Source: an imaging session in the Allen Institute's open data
# Where the eye points and what it last saw: deep visual cortex in its first hour with new pictures

A head-fixed mouse is watching one photograph flash on and off. A neuron deep in its primary visual cortex answers every flash, while a second stays silent. Then the eye jumps sideways by about four degrees. On the next flash the two cells have traded places, although the picture on the screen is the same.

In this session, about half of the strong responses to pictures depended on eye movements of that size. The same population also carried a surprisingly long memory. A picture that had been away for several minutes drew about twice the response of one seen seconds earlier. And over the hour the overall response halved, while the pictures stayed just as easy to tell apart. So the screen alone says rather little about what a typical cell will do next, yet the cells together almost always say what is on the screen.

## The circuit and the experiment

Primary visual cortex receives the retinal image by way of the thalamus. Each of its excitatory neurons responds to particular patterns in one patch of that image, its receptive field. Layer 4 takes most of the thalamic input, and layer 5 sends output to other cortical areas and to structures that guide movement. The 168 excitatory cells described here lay 375 micrometres deep, roughly where those two layers meet. They contained the calcium indicator GCaMP6f, which brightens when a cell fires, and were imaged 31 times a second.

The mouse, a seven-month-old male, had learned to lick for water when a repeating picture changed. Pictures appeared for a quarter of a second, with half a second of grey between them, and about one flash in twenty was left out. On this day all eight pictures were new to it. Five minutes of grey screen came before and after the hour-long task, and a short film ended the session.

The mouse ran during 93% of flashes, typically at 23 centimetres per second. It caught 107 of 226 changes (47%) and licked at 7 of 34 sham changes (21%), when the picture stayed the same. Its effort came and went: in successive quarter-hours it caught 80%, 42%, 78% and 15% of changes.

A response here means the percentage rise in a cell's fluorescence in the third of a second after a flash begins, with the estimated glow of the surrounding fibres removed. Eye angles are approximate, because they assume a standard eye size and camera scale.

## Each picture strongly drives a handful of cells

Sixty-two cells (37%) had a strong response, averaging over 5%, to at least one picture. Forty-five of them responded this way to just one picture, and none to more than three. That makes 81 strong responses in all, between 4 and 16 per picture. They typically reached half their height 0.13 seconds after the flash began. Faint preferences were far more common, appearing in 158 cells. Weak responses made up about half of the population's total, and may include some leftover glow.

Single flashes were sparse. About five of the 168 cells were detectably active on a repeated flash, and nine when the picture changed. A typical strongly responsive cell visibly answered only a quarter of the flashes of its best picture, though four cells answered more than three quarters. The median cell produced 2.6 calcium events a minute, and the busiest tenth of cells supplied 40% of the activity. Imaging misses many lone spikes, so true firing is less sparse than this.

Many quiet cells probably just lacked the right stimulus. The closing film drove about 50 cells very reliably, and 31 of those had no strong response to any picture.

## A few degrees of gaze can decide which cells respond

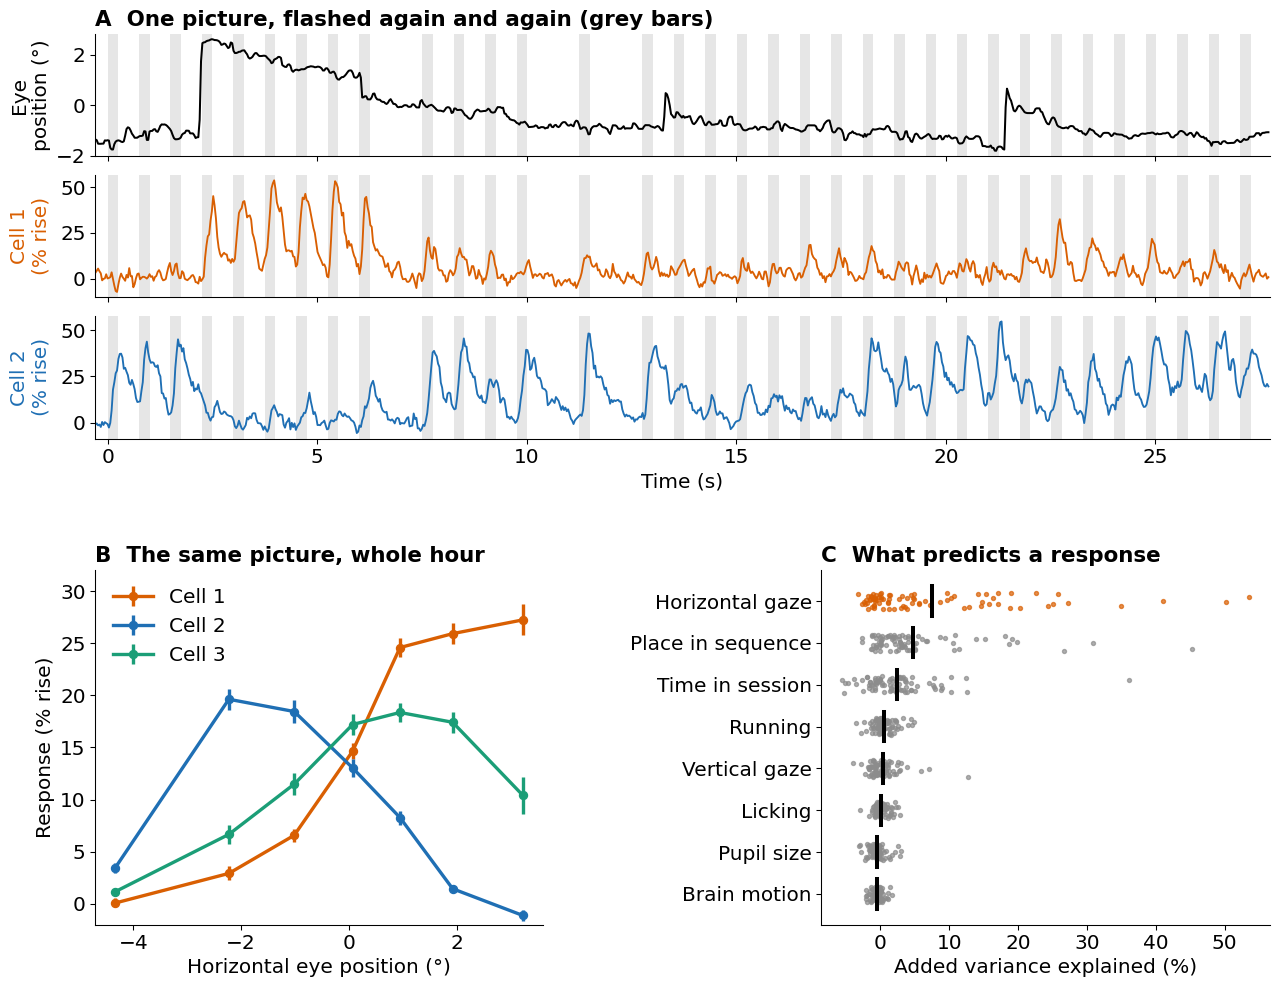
The eye moved little. It made small sideways jumps and slid slowly between them, staying within a band about 6° wide on 90% of flashes. That was enough to switch some cells on and off. Panel A shows an especially clear exchange between two cells, and panel B shows their preferences over the whole hour. Cell 1 went from a 3% response to 25% over three degrees. Cell 2 fell from 20% to about 1% over four. A third cell preferred a position between them.

Forty of the 81 strong responses, in 37 cells, depended reliably on horizontal eye position, after allowing for running, pupil size, brain motion and time. Twenty-three grew as the eye moved one way and 17 as it moved the other. Typically each degree changed the response by a fifth of its average size. The effect was immediate: across 251 gaze shifts of more than 2°, the sensitive cells, taken together, changed in the expected direction by the very next flash 81% of the time.

Gaze was among the best predictors of how a response to a given picture varied from flash to flash (panel C, where each dot is one response and the bars are means). On held-out flashes it explained an extra 7.5% of the variance on average: 3% for the median response and 54% for the most sensitive. Slow changes over the session, including pupil size, together added about as much, 6.7%. The flash's place in the sequence added 4.7%, and running only 0.5%. Running had little chance to matter in a mouse that so seldom stopped. All these factors combined explained just 19%. Most of the variation, which includes measurement noise, remains unexplained.

The likely mechanism is simple. A receptive field moves with the eye, so a small shift can carry an edge in the photograph into or out of the region that excites the cell. Two observations favour this over a signal about the eye itself. The effect depended on the picture, appearing in 11 of 16 cells for one and in none of 4 for another. And of three cells that were gaze-sensitive for two pictures, two reversed their preferred direction between pictures. The cells did not follow gaze when the screen was grey, but they were nearly silent then. Receptive fields were not mapped, so this remains an inference.

Gaze could even imitate learning. For the first two and a half minutes the eye sat about 3° off centre, and cell 1 averaged under 3% to its picture, against 18% afterwards. It looked like a cell acquiring a new response. Yet on the few early flashes when the eye was near centre, it already gave 11%.

## The eye can make cells look like rival groups

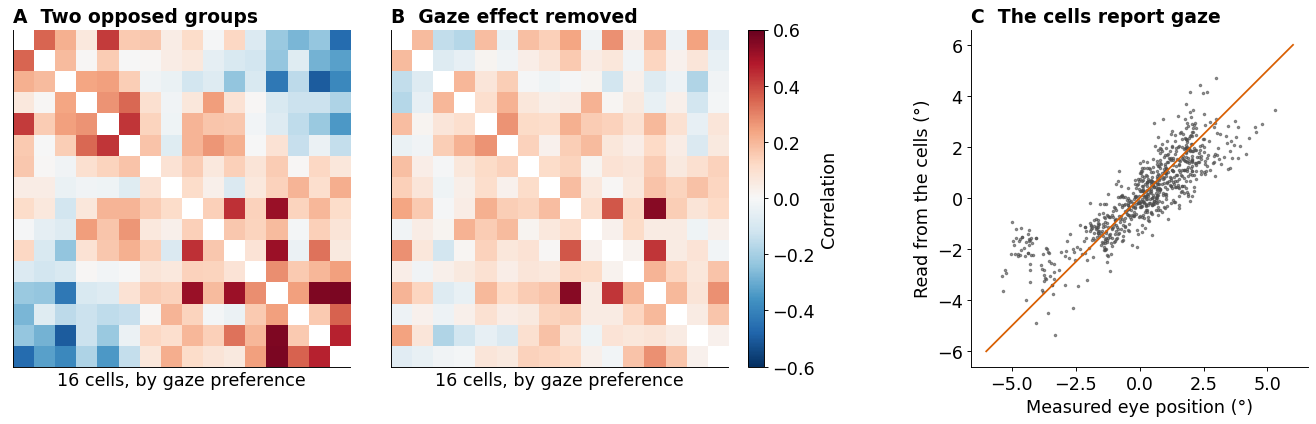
Cells that rise and fall together across repeats of a stimulus are often taken to be a connected group, and cells that alternate are taken to compete. The 16 cells driven by the most gaze-sensitive picture showed just that pattern (panel A). Most fell into two camps, correlated within each camp and anticorrelated between them. With the effect of gaze removed, the opposition largely vanished (panel B).

Pooled over pictures, pairs with the same gaze preference had an average correlation of 0.22, and pairs with opposite preferences −0.09. Without the gaze effect these became 0.12 and 0.05. Removing running and pupil size instead changed neither value. Outright opposition came mostly from that one picture; for the others, opposite pairs averaged close to zero. The camps were intermingled in the tissue, with allies no closer together than rivals.

The camps were thus largely a product of eye position, and need no mutual inhibition to explain them. They tracked it closely enough that, for the most sensitive picture, the population revealed eye position on single flashes with a median error of 0.6°, against 1.2° for a blind guess (panel C). Activity predicted more than half the variance in gaze for four of the eight pictures, and none of it for one.

Gaze did not explain all shared activity. Cells driven by the same picture kept an average correlation of 0.11 with or without it, and a few pairs stayed strongly coupled. Common input or direct connections could supply that part. Across all pairs the average was only 0.01, though it rises to 0.08 if less background glow is removed.

A recent preprint found that tiny eye movements account for nearly all shared variability in the part of marmoset visual cortex serving the centre of gaze (Ressmeyer and colleagues, 2026). In this mouse, with much coarser vision and no fovea, gaze shaped which cells varied together but left the average correlation unchanged.

## The response is lost in one flash and regained over minutes

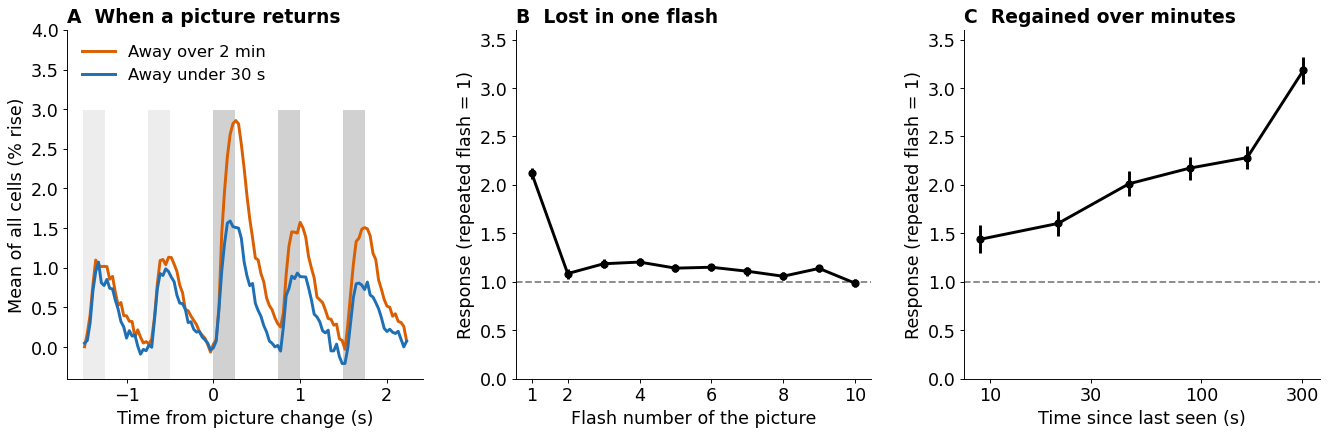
When the picture changed, the population responded 2.1 times as strongly as it did to repeats of that same picture. By the second flash the ratio was down to 1.1 (panel B). This adaptation took most from weak responses. At a change, responses that normally measured 2–5% were 1.9 times larger, whereas those above 10% were only 1.4 times larger.

Recovery was far slower than loss. A picture that returned within 15 seconds drew just 1.4 times the repeated response. After 30 to 60 seconds away it drew 2.0 times, and after more than four minutes 3.2 times, with no sign of a ceiling (panel C). The trace of a picture therefore survived hundreds of flashes of other pictures. The strong responses alone climbed less, from 1.1 to 1.8 times.

Across 224 returns, response size and length of absence had a correlation of 0.43, after allowing for picture, preceding picture, running, pupil, gaze and time in the session. No shuffled pairing exceeded 0.25. The trend appeared for seven of the eight pictures, and whether or not the mouse licked. It also held among absences longer than a minute. The surrounding fibres showed it too, so it was not peculiar to these cell bodies.

The memory belonged to the returning picture. The flash just before the change drew the same response whether the coming picture had been away for a long or a short time (panel A), so the cortex was not simply more excitable at those moments. After a long absence the following repeats also stayed about 25% larger.

One model of this task stores the previous picture in temporarily weakened synapses, assumed to recover with a time constant of 1.5 seconds (Hu and colleagues, 2021). That can explain the drop after one flash. It cannot by itself explain a difference between one minute and five, so a second, slower process must be at work. One candidate from modelling is inhibition that strengthens onto recently active cells and then gradually relaxes (Schulz and colleagues, 2021). Slow synaptic depression, here or earlier in the visual pathway, would fit too. The session cannot tell whether the trace fades with time or is overwritten by other pictures, since the two go together.

Either way, the signal at a change carries more than the fact of a change. It is graded by how long ago this particular picture was last seen.

## Over the hour, the response halves

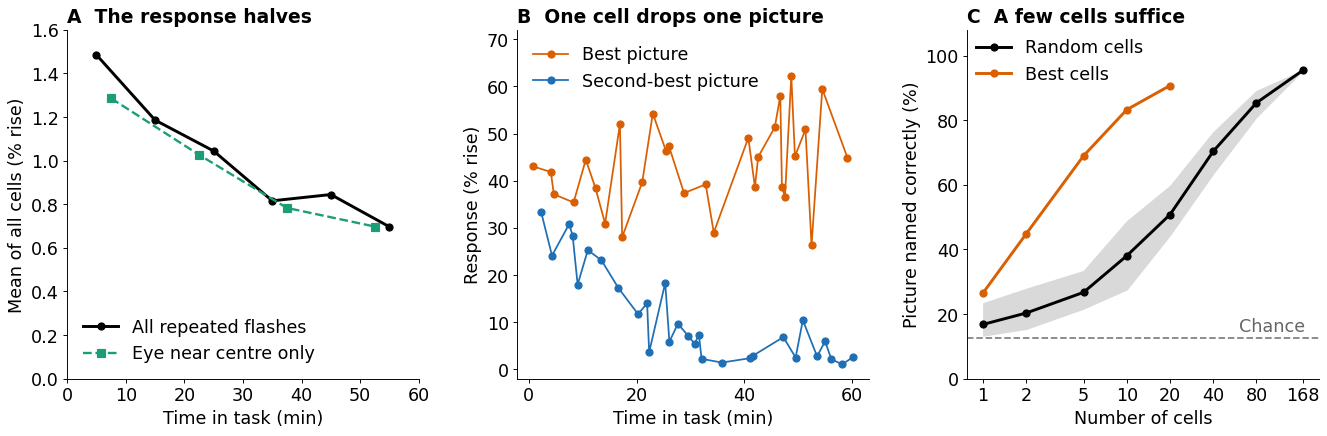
In the last quarter-hour, repeated flashes drew 53% of the response they had drawn in the first (95% interval 49–59%; panel A). All eight pictures lost ground. The loss was uneven: strong responses kept about three quarters of their size, and the many weak ones only about 40%. Of the 81 strong responses, 43 declined reliably and only 7 grew.

The measured changes in behaviour do not account for this. With gaze and running speed matched, the overall figure was 54%. The pupil widened by about a fifth during the hour, but the fall remained on the few early and late flashes with matching pupil size. Most of it had happened by the third quarter-hour, when the mouse was still catching 78% of changes.

A failing recording is also unlikely, although the tissue did drift sideways and some change in focus cannot be excluded. Spontaneous activity was about the same before and after the task, averaging 1.4 and 1.5 events per cell per minute. Cells that had faded answered the closing film about as strongly as the other responsive cells.

Most tellingly, a cell could lose one picture and keep another. In the clearest case (panel B), the response to the best picture went from 37% to 41%, while the response to the second-best fell from 24% to 4%. Loss of focus would have dimmed both. Across cells, best responses kept about 72% of their size and second-best responses 47%. That suggests a narrowing of tuning, though the difference was borderline when the pictures were ranked in another way.

Other work shows that excitatory cells in the upper layers respond less to long-familiar pictures than to new ones in this task (Garrett and colleagues, 2020). Layer 4 responses to repeated gratings also decline over minutes, through a process that needs NMDA receptors, a common trigger of synaptic plasticity (Chaloner and Cooke, 2022). The decline here may be the first hour of familiarity, with weak inputs slipping below firing threshold while the strongest still get through. That is a guess. No familiar pictures were shown for comparison, so ordinary long-lasting adaptation is equally possible.

## The identity of the picture survives all of this

From a single held-out flash, the 168 cells identified which of the eight pictures was showing 95% of the time, where chance is 12.5% (panel C above). Ten random cells managed 38% and forty managed 70%. A few dependable cells went a long way: the best five gave 69%, and the best ten 83%. Yet they were not essential, for without those ten the rest still scored 92%.

Halving the response cost nothing. Accuracy on repeated flashes was 94% in the first quarter-hour and 96% in the last. A readout fitted only to the first quarter-hour still scored 90% in the last, so the late pattern was largely a thinned version of the early one.

Gaze had a real but limited cost. A readout fitted with the eye on one side scored 94% there, and 81% with the eye about 4° away. The probable reason for this tolerance is sparseness. Different pictures strongly drive largely separate sets of cells, so gaze and adaptation mostly rearrange activity within a picture's own set.

## The cells see changes that the mouse lets pass

The cells were less good at signalling that a change had occurred. They distinguished a change from the flash before it 78% of the time, against a chance level of 50%.

They also said little about what the mouse would do. They identified the new picture on 97% of caught changes and 96% of missed ones. Caught changes did evoke 32% more activity, but misses were concentrated late in the session, when responses were small. After allowing for time, picture, length of absence and running, the difference shrank to 3%, with a standard error of 6%, though discrete calcium events kept an uncertain excess of about 20%. The mouse caught more pictures returning after two minutes or more than within 30 seconds (56% against 35%), but that trend was not reliable once other factors were considered. The decision to lick probably depended mostly on motivation and on circuits further on.

Omitted flashes reliably excited only one of the 168 cells, so this population carried almost no signal of a missing picture. The flash after the gap, however, drew about a fifth more activity than the flash before it, as expected from a little extra recovery. While engaged in the task, the mouse licked at 40% of those flashes, against 17% of ordinary repeats. This fits the idea that it treats a release from adaptation as a change (Hu and colleagues, 2021).

Eye movements did not fool it in the same way. A gaze shift of more than 2° swapped some of the active cells and raised the population response 13% above an already high preceding flash. That put it about 30% above ordinary repeats, as high as after a gap, yet the mouse licked at only 15% of those flashes. A larger response in these cells was therefore not enough to prompt a lick. Perhaps the mouse reacted to the broken rhythm of a gap. Or perhaps later circuits, informed that the eye has moved, discount the result. One plane of cells in one mouse cannot settle which. It does show the problem those circuits face: the same picture keeps arriving on a shifting set of cells, at a strength set by the last several minutes of seeing.

